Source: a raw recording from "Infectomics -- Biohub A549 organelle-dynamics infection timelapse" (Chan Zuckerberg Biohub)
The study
Live A549 human lung adenocarcinoma cells carrying fluorescent reporters were imaged in 3D on Mantis, a correlative label-free and light-sheet microscope. With this marker, 81 fields were filmed in each of three conditions: uninfected, dengue virus at MOI 5 and Zika virus at MOI 5. The archive collects organelle dynamics during infection; nobody chose this field for what it shows, and it may be uneventful.

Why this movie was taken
It is one field of the dengue well, B3. Left: fluorescence, green = CAAX-mScarlet (plasma membrane), magenta = H2B-IFP (nucleus). Right: label-free phase of the same field, one plane. No channel reports which cells are infected. There are 11 frames, 120 min apart, from 5 h to 25 h after infection (taking the archive's 'hours post perturbation' as the first frame); 0.260 µm per pixel. Fluorescence is a projection that may not span the cells' whole depth, with gamma 0.7 and fixed contrast; the brightest parts can saturate. Bleaching, drift and focus are uncorrected. Fields of one well can overlap, so they are not independent replicates.

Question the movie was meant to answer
What, if anything, changes in the cells' membranes, nuclei, shape, number and label-free appearance over this period in a dengue-exposed well?

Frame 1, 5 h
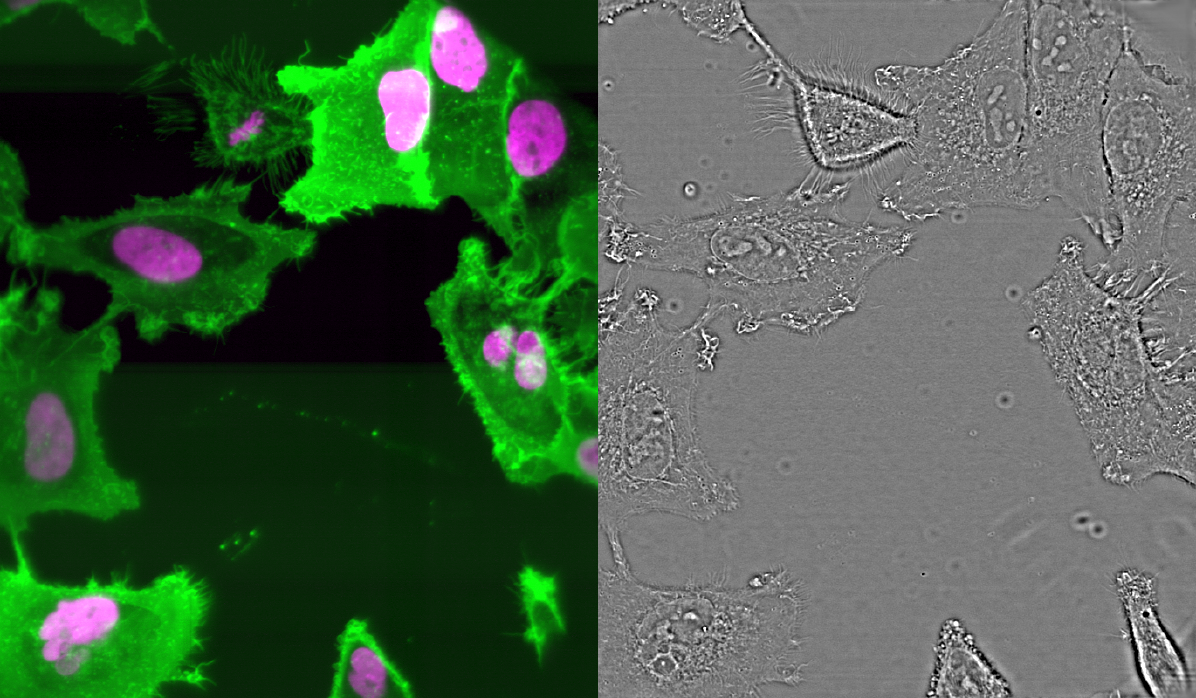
These are A549 lung epithelial cells, an aneuploid tumour line that crawls, spreads and divides on the dish. CAAX-mScarlet is lipid-anchored mainly in the plasma membrane, so it outlines ruffles and filopodia, while H2B-IFP rides on chromatin and reports nuclear shape and mitosis. From other work, dengue enters by endocytosis, releases its RNA from endosomes and replicates on remodelled ER membranes, with new virions usually released from roughly half a day onward. At 5 h few visible effects are expected, and no marker shows which cells are infected.

The culture is sparse and looks viable. Most cells are flat and well spread, with ruffled, spiky margins, intact nuclei and clear nucleoli in phase. One cell is in mitosis: its chromatin forms a compact metaphase-like plate, and its contracted body is ringed by fibres, probably retraction fibres that keep it anchored. Faint membrane dots on bare substrate may be remnants left by a migrating cell. Two cells have abnormal nuclei, one split into several bodies and one lobed; earlier mitotic errors are the likeliest cause, though early death cannot be excluded. Reporter brightness varies widely between cells, probably reflecting expression level. This is the baseline for later change.

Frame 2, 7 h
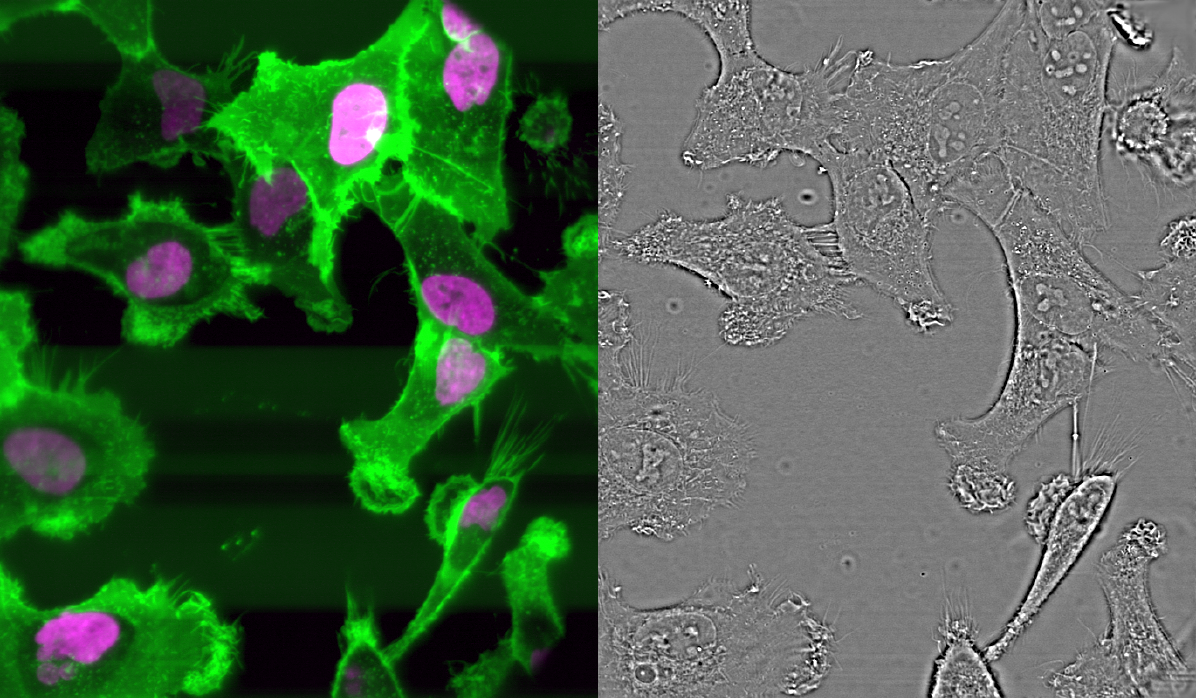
The culture is doing what uninfected A549 cells do: dividing and crawling. The metaphase cell is gone, and two flat, dimly labelled cells with single nuclei now lie beside its former site. They are probably its daughters, which would mean anaphase, cytokinesis and respreading all fit within two hours, although the division itself was missed.

Neighbours have moved into the gap, several polarised with a ruffled front; one trails a long, thin tail, as expected when actin pushes the front forward while rear adhesions release slowly. The cell with the split nucleus can no longer be identified with confidence, so its fate is open. The cell with the lobed nucleus keeps that shape and still ruffles broadly, favouring a stable defect over early death. Near the upper cluster, a small rounded cell with membrane strands on the substrate has contracted, from mitosis, detachment or early death; its weak H2B does not decide which. Nothing here points specifically to dengue.

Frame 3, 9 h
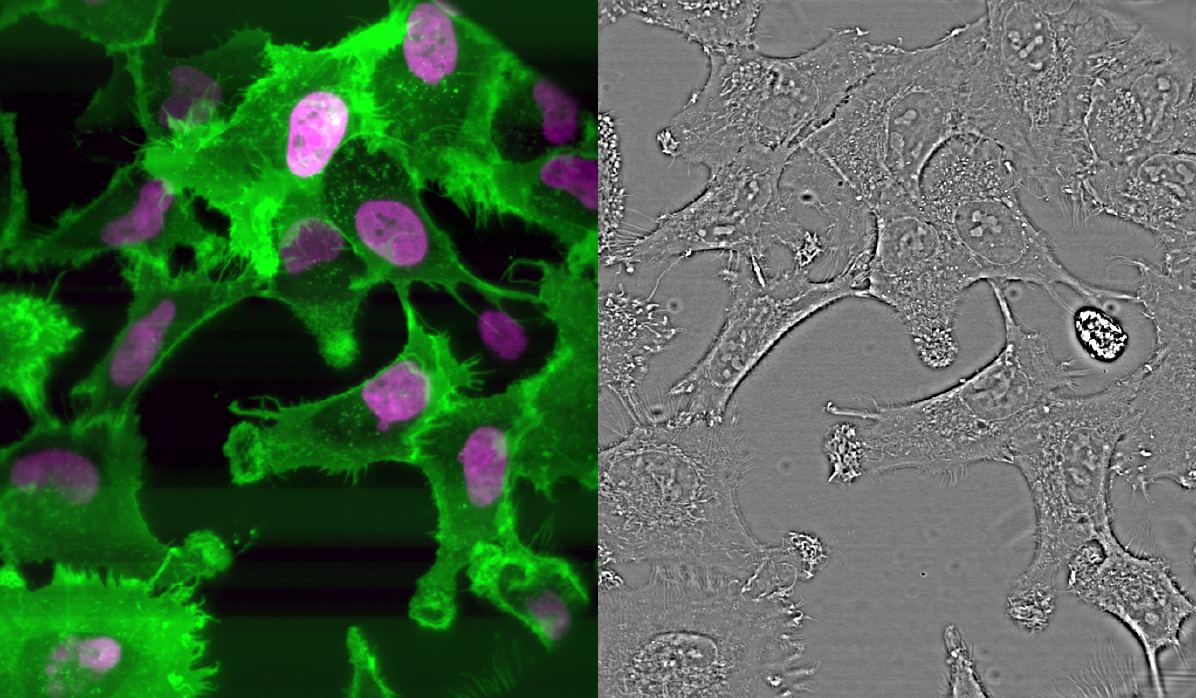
The culture keeps crawling and knitting together, and a probable dead body now lies in the gap beside the central cells. It is compact and highly refractile, about 12 by 16 µm. It carries H2B but almost no CAAX membrane signal, so it is probably a shrunken corpse or a leftover nucleus; its chromatin is a single smooth oval, without apoptotic fragments. A similar refractile body lay beside the upper cluster at 7 h, about 80 µm away, so it may be loose and have drifted in rather than died here. One such body does not implicate dengue, since cultures shed dead cells anyway.

The living cells remain spread with visible nucleoli. Several push out lobes ending in a dense ruffled cap, probably actin-driven leading edges. A cell with such a cap, probably the one above the tailed cell at 7 h, now carries a small chromatin bud on its nucleus, perhaps a bleb or attached micronucleus. The small rounded cell by the upper cluster is gone, and two flat cells with irregular nuclei occupy its place. They could be its daughters, but respreading, or detachment followed by immigration, would look similar. The cell with the lobed nucleus is still well spread. No mitosis is visible.

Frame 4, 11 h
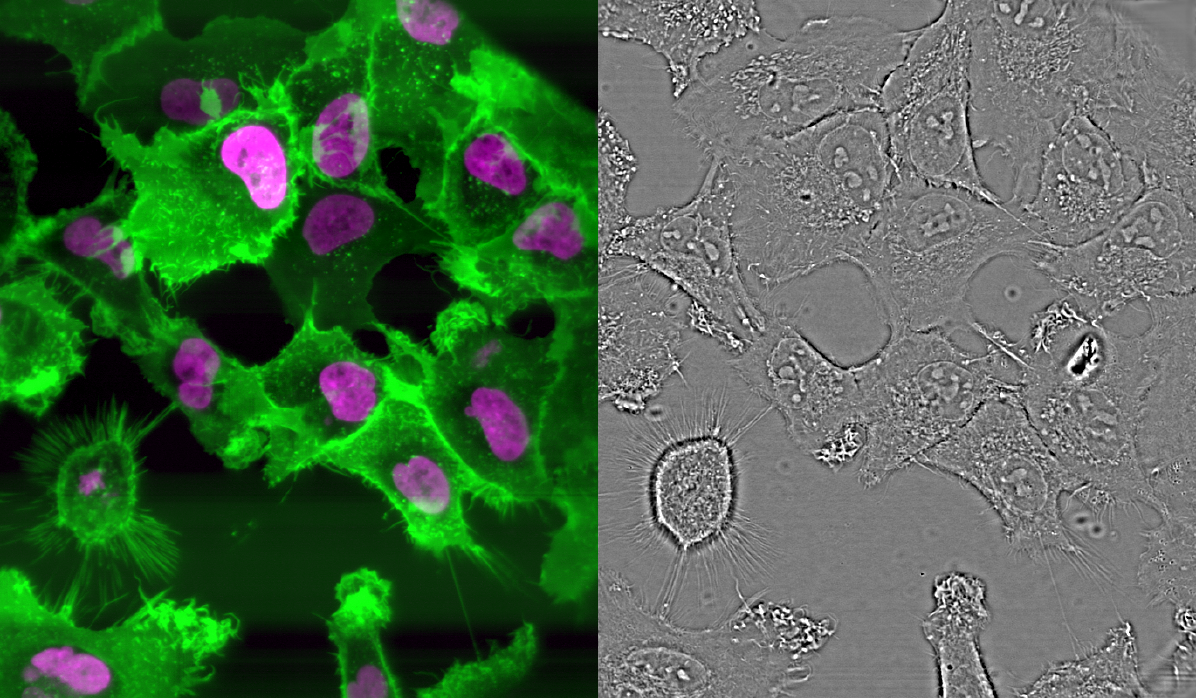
One cell has let go of most of the substrate and rounded up, most likely to divide. It sits where a broad, flat cell lay at left at 9 h, probably the same cell, and it is ringed by dense CAAX-labelled retraction fibres that mark its former footprint. Phase shows no nuclear outline or nucleoli, and H2B is a small central clump, which fits mitotic condensation with nuclear envelope breakdown. The clump is small for a full plate, though the projection may miss part of it, so early death remains possible; membrane blebs are absent.

The dead body is still there and still highly refractile, but it looks narrower and its projected H2B has fallen about sixfold. Its chromatin may be breaking down, or it may have tipped or lifted out of the projected depth. It now overlaps a living cell beside a ruffled cap. Engulfment is one guess, but a corpse lying on or under that cell would look the same.

The other cells have spread and met across the central gap, keeping clear nucleoli. The budded nucleus can no longer be assigned securely. No change here requires dengue.

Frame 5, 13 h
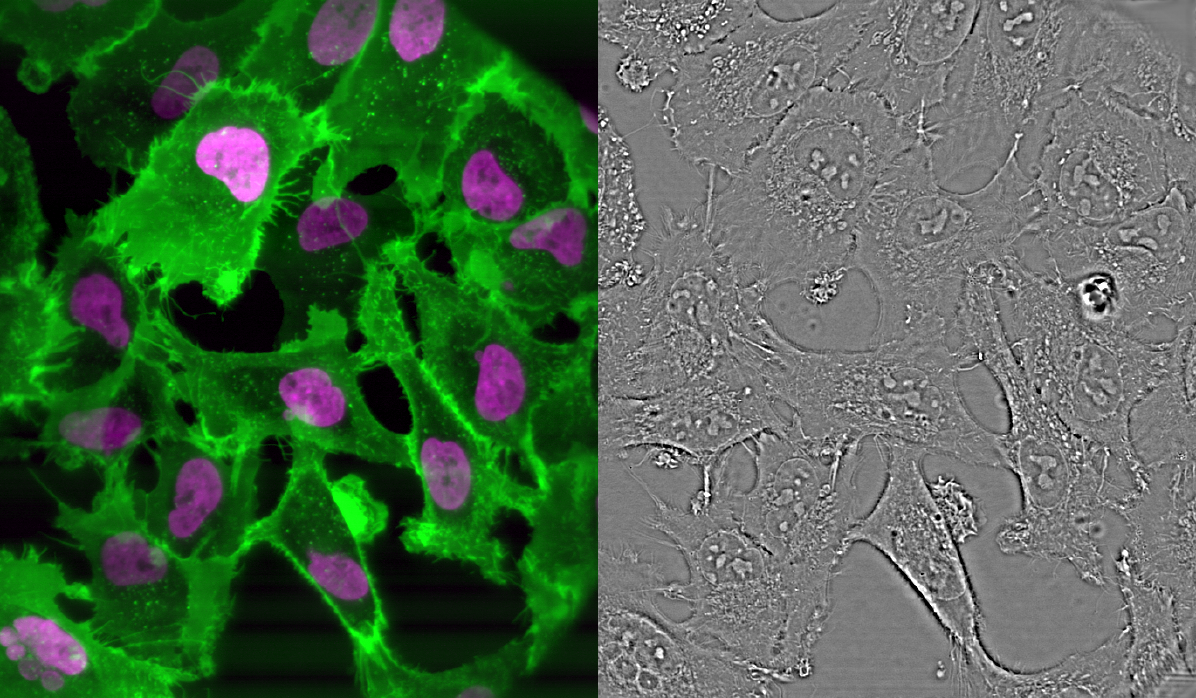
The rounded cell has most likely divided. The round body and its halo of retraction fibres are gone, and two flat cells with similarly dim H2B and single nuclei flank its former site. They are probably its daughters, already respread with visible nucleoli. That favours mitosis over the early death I left open, although anaphase was missed and neighbours have also moved in, so the pairing is inferred.

Crawling is closing the lower gap: the ruffle-capped cell has advanced about 25 µm and now touches the central cell, while its cap lies along its flank, perhaps because contact quenched protrusion at the front.

The dead body looks rounder and remains highly refractile, with very little H2B left in the projection, and lies among living cells. Its persistence argues against rapid digestion; engulfment remains unproven.

The lower-left cell whose nucleus was already lobed at 5 h now shows it as several rounded lobes, yet it stays spread with nucleoli. A defect kept for eight hours favours mis-segregation or an abnormal nuclear envelope over apoptosis. Nothing here is specific to dengue.

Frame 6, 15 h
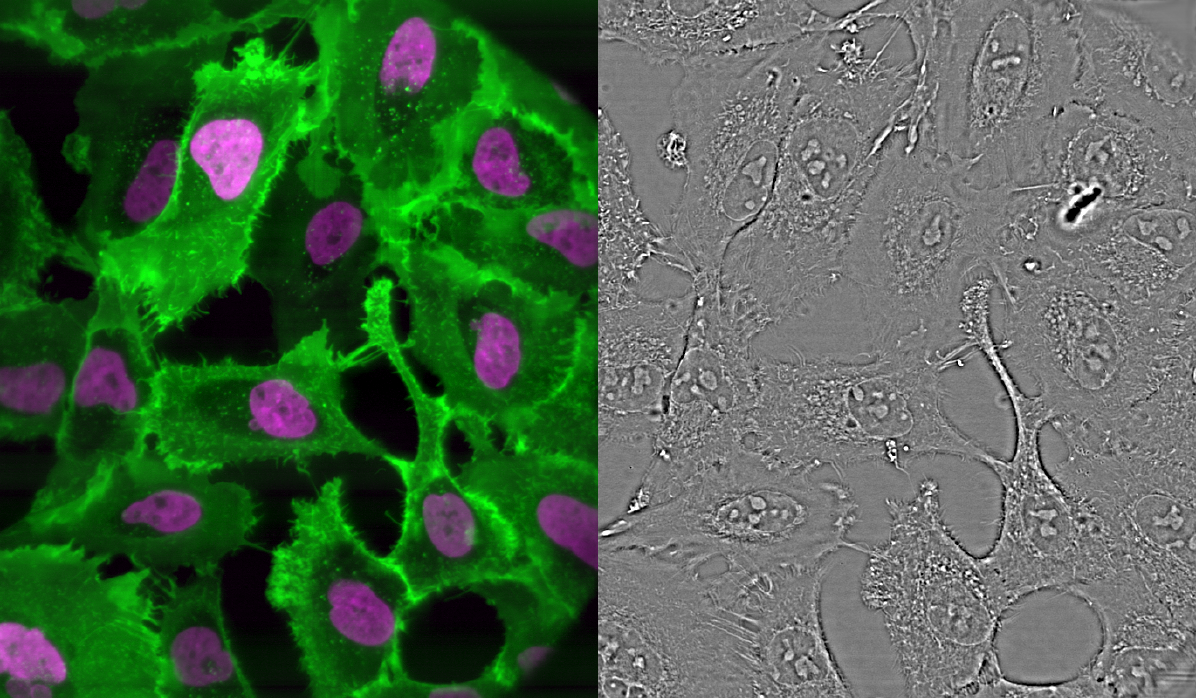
Crawling and repolarisation dominate this interval, and the sheet loosens near its centre instead of filling in. The cell that had advanced to touch the central cell has pulled back from it. Its flank cap is gone, and it now spreads a broad, ruffled margin on the opposite side, probably because Rac-driven actin assembly has shifted there after contact. Its right-hand neighbour has moved its body about 12 µm away, drawing its upper process into a thin stalk with a ruffled tip that still holds the central cell by fibres. Traction against persistent adhesions is the likely cause.

The central cell keeps a small chromatin bud on its nucleus, faintly visible at 13 h too, yet remains well spread. The refractile dead body now seems to lie about 20 µm away, elongated and without clear H2B. It has probably been moved or deformed, though a different piece of debris is possible.

No cell is rounded for mitosis, and nucleoli remain clear. At 15 h, nothing resembles a dengue cytopathic effect, which does not exclude infection.

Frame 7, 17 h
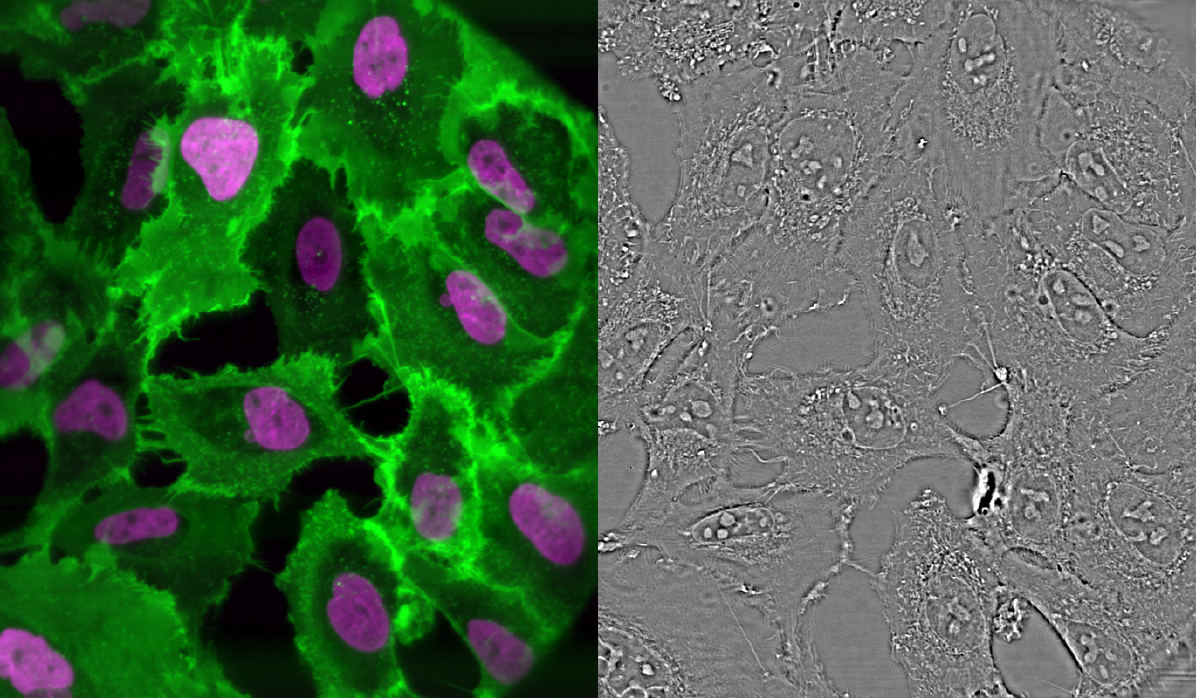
The stalked cell has recovered its spread form. Its long upper process has shortened by about 20 µm and been absorbed into a broad body ruffled along much of its edge, while its nucleus moved slightly toward the old stalk. Probably the tip's adhesions failed and Rac-driven spreading resumed; thin membrane tethers across the gap still link it to its neighbours. Below it, a neighbour has crawled into the rounded gap.

A CAAX-rich, H2B-negative vesicular clump, granular in phase, has appeared beside the lower ruffled cell. It is probably shed membrane or a cell fragment, though a retracted process is possible.

The refractile body is gone from its 15 h place, and a similar one lies about 80 µm away. If it is the same body, so long a jump means it is loose on top of the sheet, not held inside a cell.

The central nucleus keeps its bud and an upper-right neighbour has one too, faintly present at 15 h. No mitosis or clear dengue cytopathic effect is visible.

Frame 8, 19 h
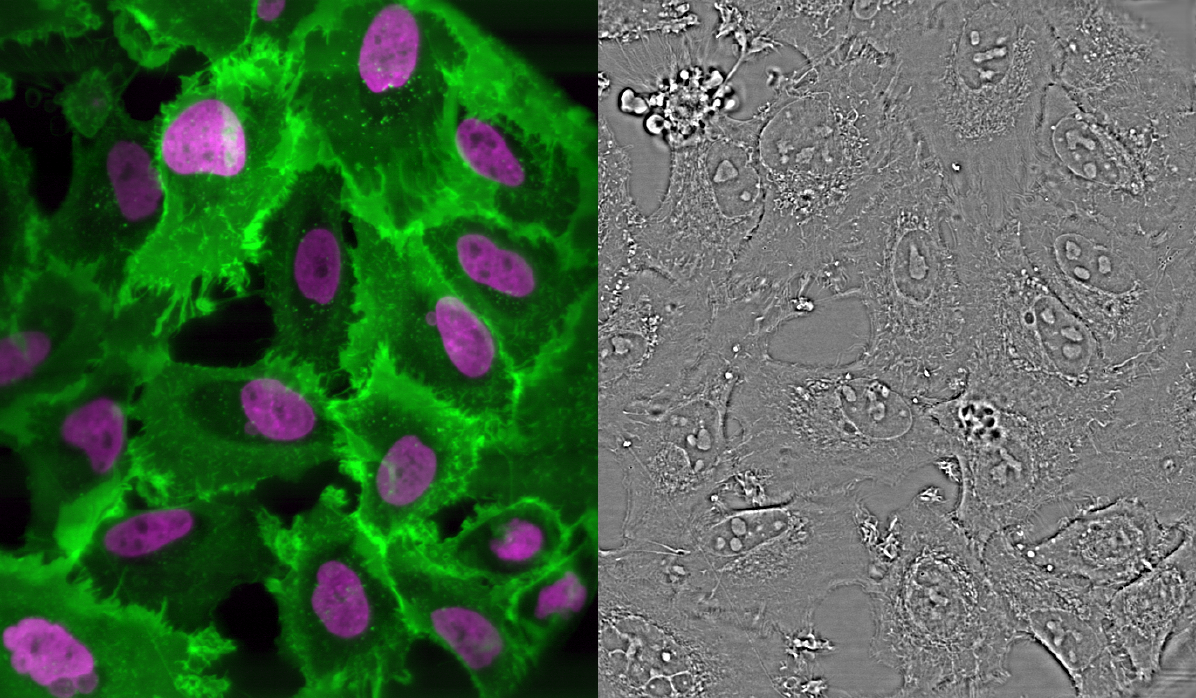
A cell is now dying at the upper left, and another has probably divided at the lower right. The dying cell has pulled in from the substrate, leaving radiating fibres, and its surface has broken into large refractile blebs with dim CAAX. Actomyosin contraction during apoptosis typically does this, although another form of lysis is possible. Its H2B is almost absent, but a contracted cell can rise above the projected depth, so that alone proves nothing. It is the clearest death so far, but one death does not identify dengue.

At the lower right, two small, dense nuclei replace a single large one, in adjacent cells with thick margins. Together they carry about three-quarters of its H2B signal, as expected when one chromatin mass is shared between two daughters and the reporter bleaches a little. The daughters have only partly respread; mitosis itself was missed.

The formerly stalked cell has spread across the round gap. A vacuole-like cluster has appeared over it near where the refractile body lay, most simply that loose body resting on top and slightly out of focus, though uptake would look similar. The central and upper-right nuclei keep their buds, favouring stable defects. Most cells remain spread with clear nucleoli.

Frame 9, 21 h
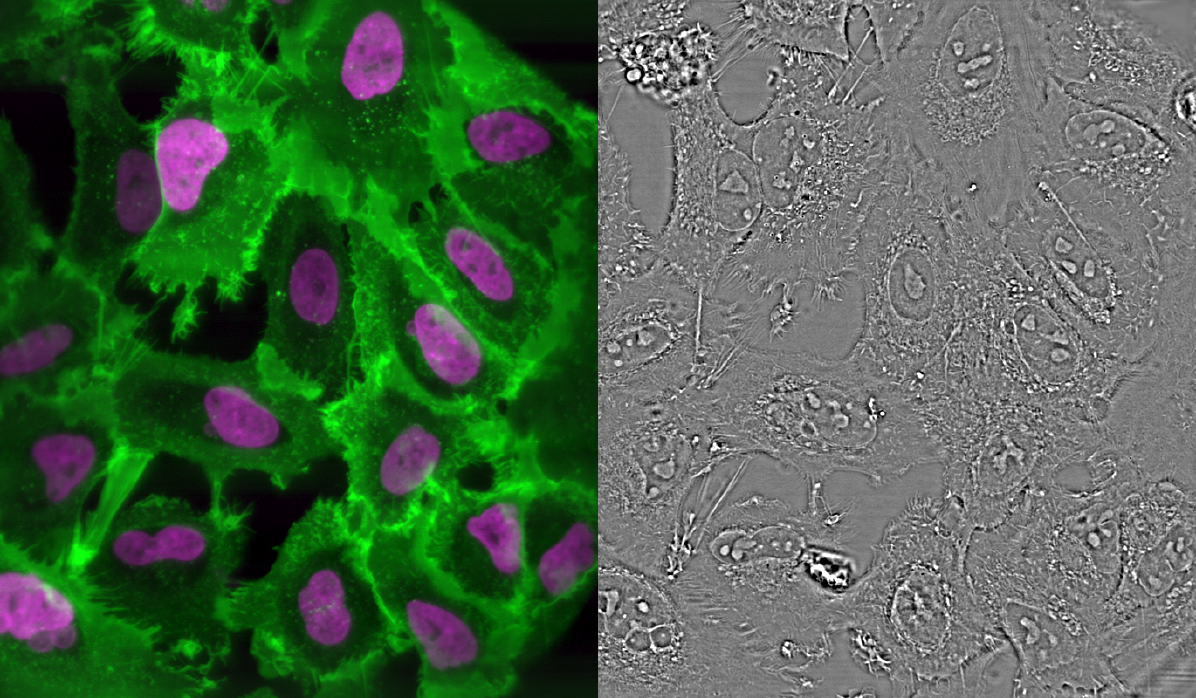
The sheet is pulling apart again at its centre. The central cell's lower margin and its lower neighbour, in contact at 19 h, have separated across bare substrate, leaving only a thin CAAX-labelled tether and, to the left, a taut, striated membrane strap. Contractility has probably outpulled cell-cell contacts while some adhesions held.

The lower neighbour's nucleus has changed from a smooth oval to a waisted dumbbell. Phase still shows nucleoli and the chromatin is not condensed, so this is neither mitosis nor apoptotic fragmentation; contractile actin squeezing the nucleus is a plausible cause, and infection need not be. A refractile body now abuts one end of it, so local pressure is another possibility. This is probably the loose dead body, which has left the vacuole-like cluster's place about 55 µm away; that rules out lasting uptake there.

The dying cell's large blebs have collapsed into a compact, granular mass, which supports death. The lower-right pair have flattened, with larger nuclei and clear nucleoli, as expected of respreading daughters, although both nuclei are already irregular in outline. Most cells remain spread, without a clear dengue cytopathic effect.

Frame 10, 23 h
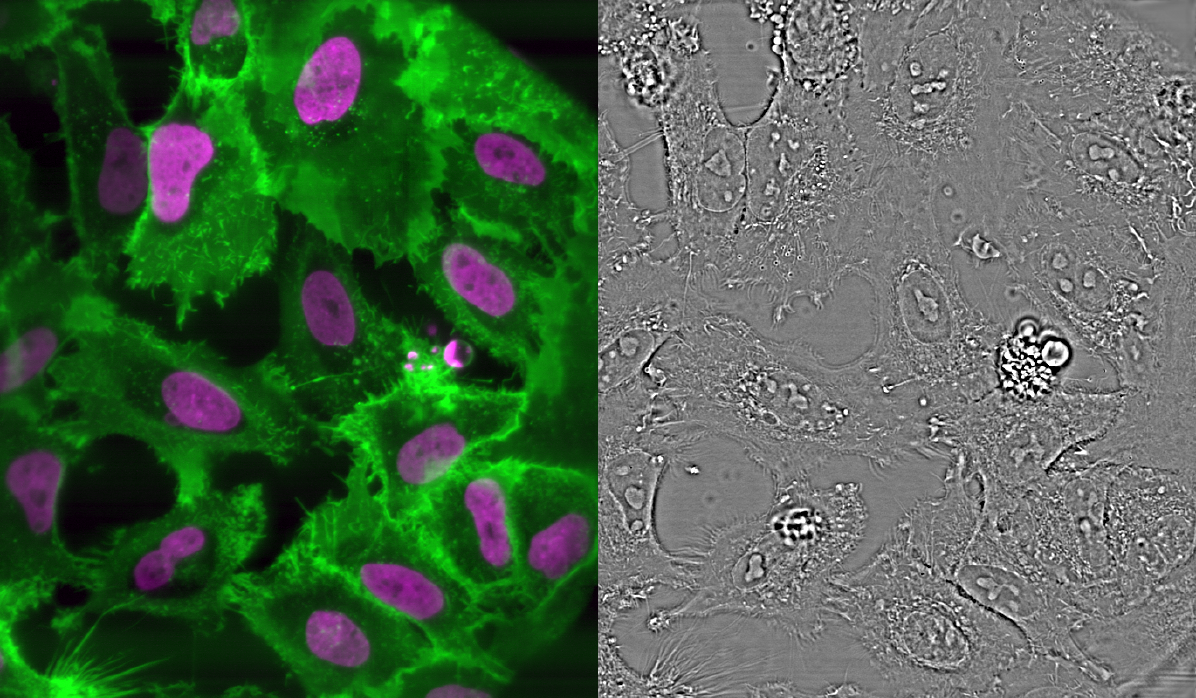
A cell right of the central cells has died within two hours, most likely by apoptosis. At 21 h it was flat with an intact nucleus and visible nucleoli. Now that nucleus is missing, and in its place lie bright, compact H2B spheres beside a shrunken, granular body with refractile blebs, as expected when caspases drive chromatin condensation, nuclear fragmentation and blebbing. It was the upper-right cell with the budded nucleus, so the bud I called a stable defect may have belonged to a compromised cell. This is the second clear death and fits dengue-induced apoptosis, but mitotic damage or ordinary turnover would look the same.

The dumbbell nucleus has turned and its waist has narrowed, so the constriction has lasted about two hours; the refractile body now overlaps the same cell. That cell's tether to the central cell has thickened into a broad bridge, so contact is being rebuilt there, while the striated strap has gone. At lower left, the multilobed nucleus has left view and radiating fibres remain, from retraction or rounding. Most cells remain spread.

